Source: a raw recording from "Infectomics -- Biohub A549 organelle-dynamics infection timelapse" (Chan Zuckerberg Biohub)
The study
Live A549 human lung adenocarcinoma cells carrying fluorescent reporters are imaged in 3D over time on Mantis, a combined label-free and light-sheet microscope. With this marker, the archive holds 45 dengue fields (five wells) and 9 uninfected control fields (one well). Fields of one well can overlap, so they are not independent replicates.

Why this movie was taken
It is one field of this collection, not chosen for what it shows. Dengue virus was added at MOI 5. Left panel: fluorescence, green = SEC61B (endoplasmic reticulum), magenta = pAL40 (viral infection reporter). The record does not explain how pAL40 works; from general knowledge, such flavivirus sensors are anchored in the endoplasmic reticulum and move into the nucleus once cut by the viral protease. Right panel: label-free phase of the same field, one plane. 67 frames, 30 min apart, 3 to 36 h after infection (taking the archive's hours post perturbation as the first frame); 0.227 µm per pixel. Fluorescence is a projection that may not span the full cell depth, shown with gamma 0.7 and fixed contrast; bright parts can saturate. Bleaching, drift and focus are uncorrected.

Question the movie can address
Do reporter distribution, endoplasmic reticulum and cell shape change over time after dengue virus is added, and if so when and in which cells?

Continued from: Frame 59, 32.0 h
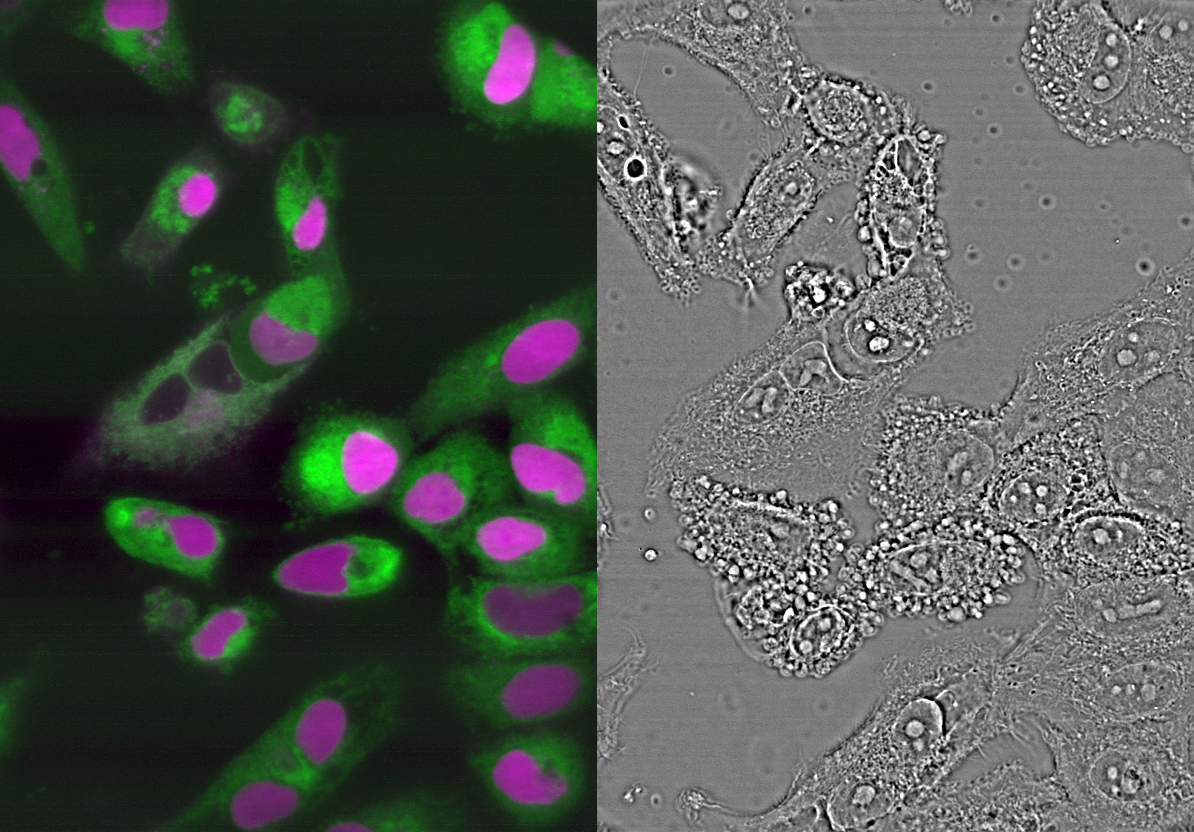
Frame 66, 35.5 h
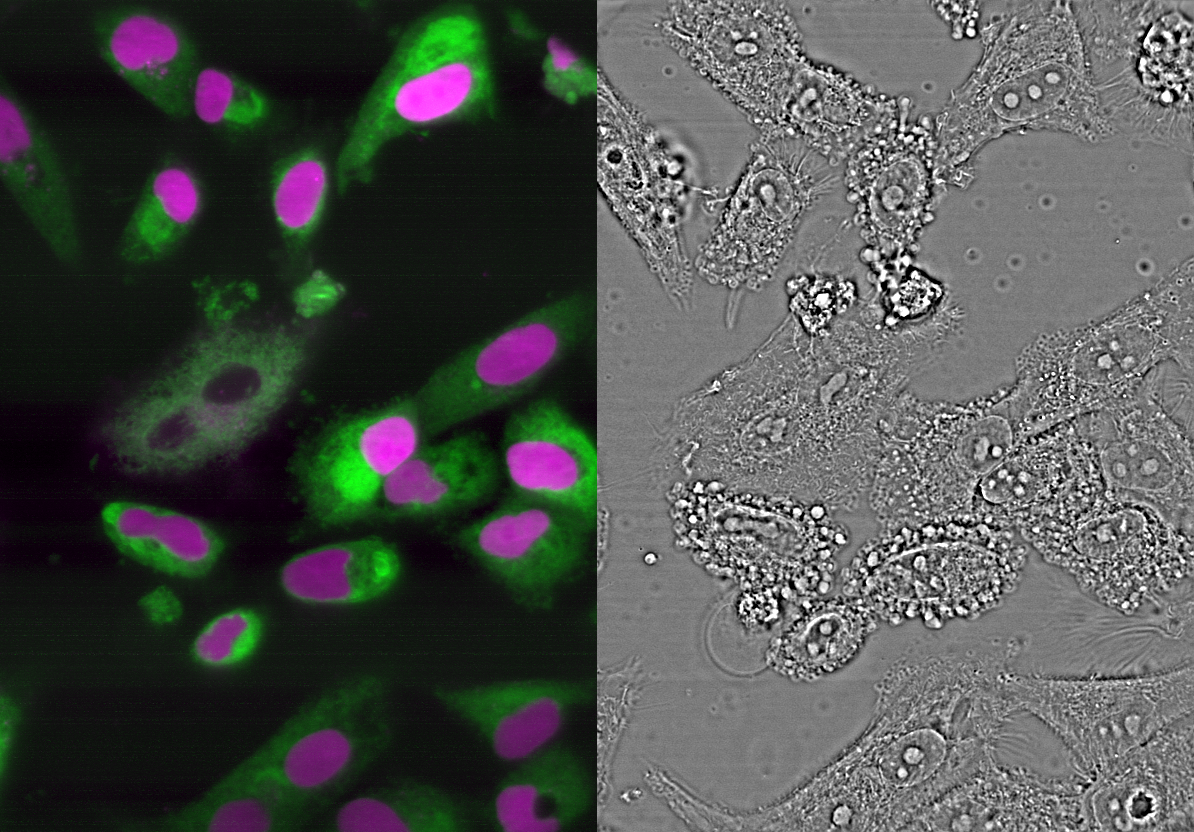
Another cell with nuclear pAL40 dies: the one pressing on the long-dark binucleate cell, the second daughter of the left-hand neighbour. Still spread at 33.0 h, it is a refractile ball of clumped SEC61B by 34.0 h, its nuclear reporter lost, probably through nuclear breakdown in an apoptosis-like death. Both lineages whose reporter rose first are now gone. Its nucleus had dimmed over many hours before death, as the first cell to die had, so brightness at the moment does not predict death but early onset may. Once it collapses, the binucleate cell's squeezed nucleus relaxes to an oval, confirming contact deformation, and still excludes pAL40. A positive cell at the upper right edge is probably also dying, with a refractile body and shrunken pAL40 remnant at 35.5 h.

Other cells recover. The small daughter fills its nucleus from 32.5 h, favouring delayed envelope rebuilding or import over the lasting damage I considered. The narrow upper cell clears its vacuoles as its nucleus enlarges by 34.5 h. The two lobes in the left cell of the lower cluster rejoin as one long nucleus by 35.0 h, so they were a reversible deformation rather than fragments. Beside the lower-cluster corpse, a smooth balloon appears in phase, probably swollen membrane from secondary necrosis. Two uninfected fields show no new corpses over the same hours, so infection-associated death is likely, although those controls come from one well.

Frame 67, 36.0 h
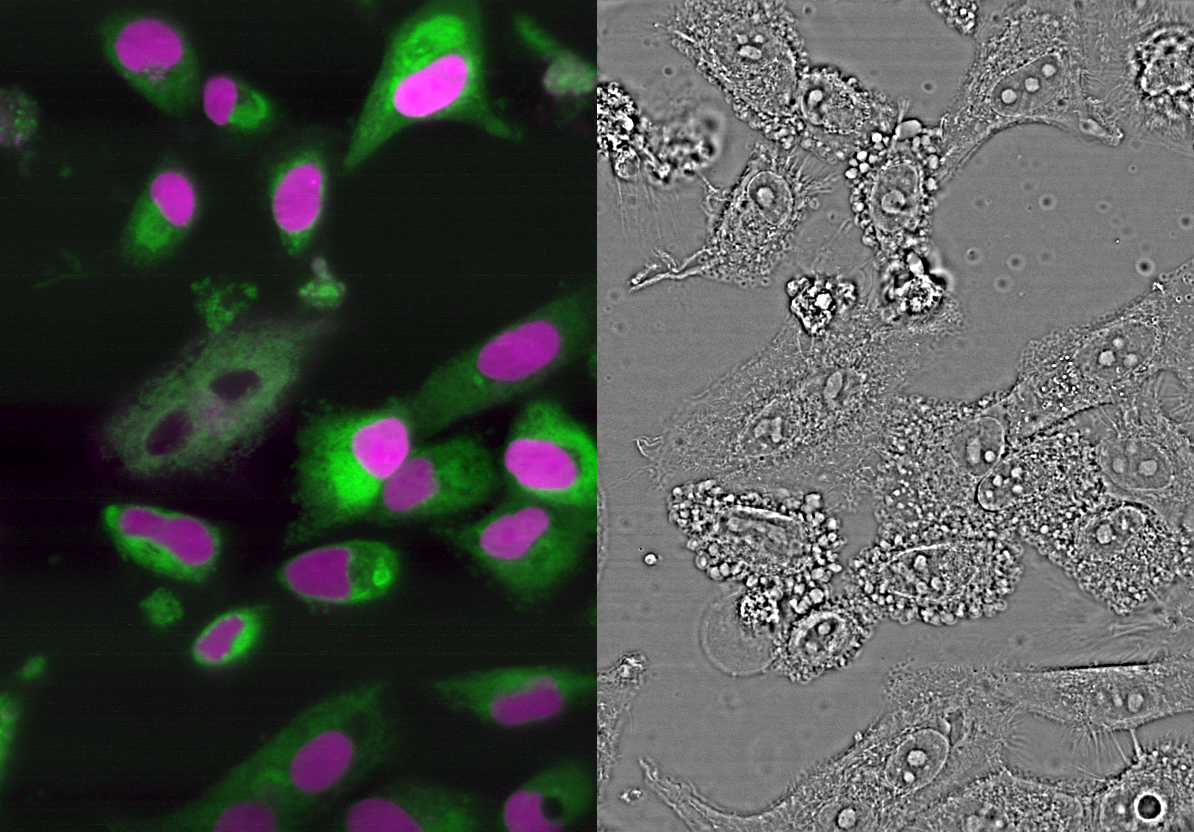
A further cell with nuclear pAL40 dies, at the upper left edge: still spread with a filled nucleus at 35.5 h, by 36.0 h it is a refractile cluster of SEC61B-containing blebs without a nuclear pool. Collapse within one interval again resembles apoptosis. The cell at the upper right edge loses its last compact pAL40 remnant, supporting my reading that it was dying.

Survivors change little. The dimmer of two touching central nuclei smooths from lobed to oval, another reversible deformation, while the binucleate cell still excludes pAL40, retaining haze between its nuclei and fine ER.

By 36 h, probable viral protease activity has therefore appeared early and unevenly, from about 5 h, well before the deaths, and remained compatible with division. Nuclei in two uninfected fields never fill, which ties the nuclear signal to infection. ER clumping often reversed in single cells, yet dense ER became common only in the dengue fields examined, so it marks an infected population better than an infected cell; vacuolation also occurs without infection. The deaths I could follow struck positive cells, including every descendant of the two first responders, and the uninfected fields gained no new corpses. A viral cause is likely, though the controls come from one well.

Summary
SEC61B marks the endoplasmic reticulum, where dengue proteins are made in other work. pAL40 probably enters the nucleus when viral protease cuts it. At 3 h the cells had fine ER and mostly extranuclear pAL40. Nuclear reporter rose from about 5 h in two undivided cells, was clear by 7.0 h, and filled most nuclei by 11.0 h, while one cell stayed dark. Positive cells kept dividing: pAL40 dispersed when the envelope opened and usually refilled daughter nuclei within 30–60 min, consistent with import of already cut reporter. The dark cell divided at about 17.0 h, and its nuclei, probably in one binucleate cell, still excluded pAL40 at 36.0 h. Dense ER masses became common in positive cells and dispersed again, nuclei bent and relaxed, and vacuoles swelled from 24.0 h and often cleared. Positive cells died in an apoptosis-like way from 15.0 h. The first to die was one of the two first responders (15.5 h); both daughters of the other followed (22.0 and 34.0 h), with further deaths at about 30.5 and 36.0 h.

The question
Largely answered for the reporter. Its distribution changes early and unevenly: compare 3.0 h with 7.0 and 11.0 h, and the dark lineage with its neighbours at 16.5, 24.0 and 36.0 h. Nuclei in two uninfected fields never fill through 36 h, even after division, and a second dengue well fills over similar hours, so slow leakage is an unlikely explanation. Onset near 5 h is earlier than the roughly 8 h reported for a similar sensor in U2OS cells [PMC9640912]. ER changes too: dense SEC61B rises to about 6% of the cell area near 20 h and then recedes, against under 1% in the uninfected fields. Single cells are less readable, since the mass seen from 10.0 to 15.5 h in one positive cell had spread by 16.5 h. Vacuoles also appear in the negative cell (24.0–25.5 h) and, more sparsely, in uninfected cells. Deaths struck positive cells, and no new corpses were seen in the uninfected fields. A viral cause is likely but not proven, because the controls come from one well and infection was not stained directly.

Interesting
1. One lineage excluded nuclear pAL40 for 36 h despite division among positive neighbours. It may have escaped infection, restricted the virus or carried reporter that cannot be cut or imported. Its exclusion is certain, its cause unknown. Stain the same cell for NS3 and double-stranded RNA, and sequence its reporter.

2. Daughters of strongly positive cells refilled quickly, those of a nearly negative mother filled gradually (13.0–14.5 h), and daughters of the dark cell and of uninfected cells did not fill. Inherited cut reporter could therefore make daughters look infected without new protease activity. I am fairly confident of the re-import, less of the fast-slow contrast, which rests on few divisions. Add a protease inhibitor just before mitosis, and use a non-cleavable reporter.

3. The two cells whose reporter rose first left no survivors: one died at 15.5 h and the daughters of the other at 22.0 and 34.0 h, while central and tapered lineages that turned on later lived to 36 h. Early onset may reflect a larger viral dose that also shortens survival, and sisters may inherit that fate at different speeds. The lineages are clear, but two are too few to exclude chance. Measure onset and death time by lineage across all the dengue wells.

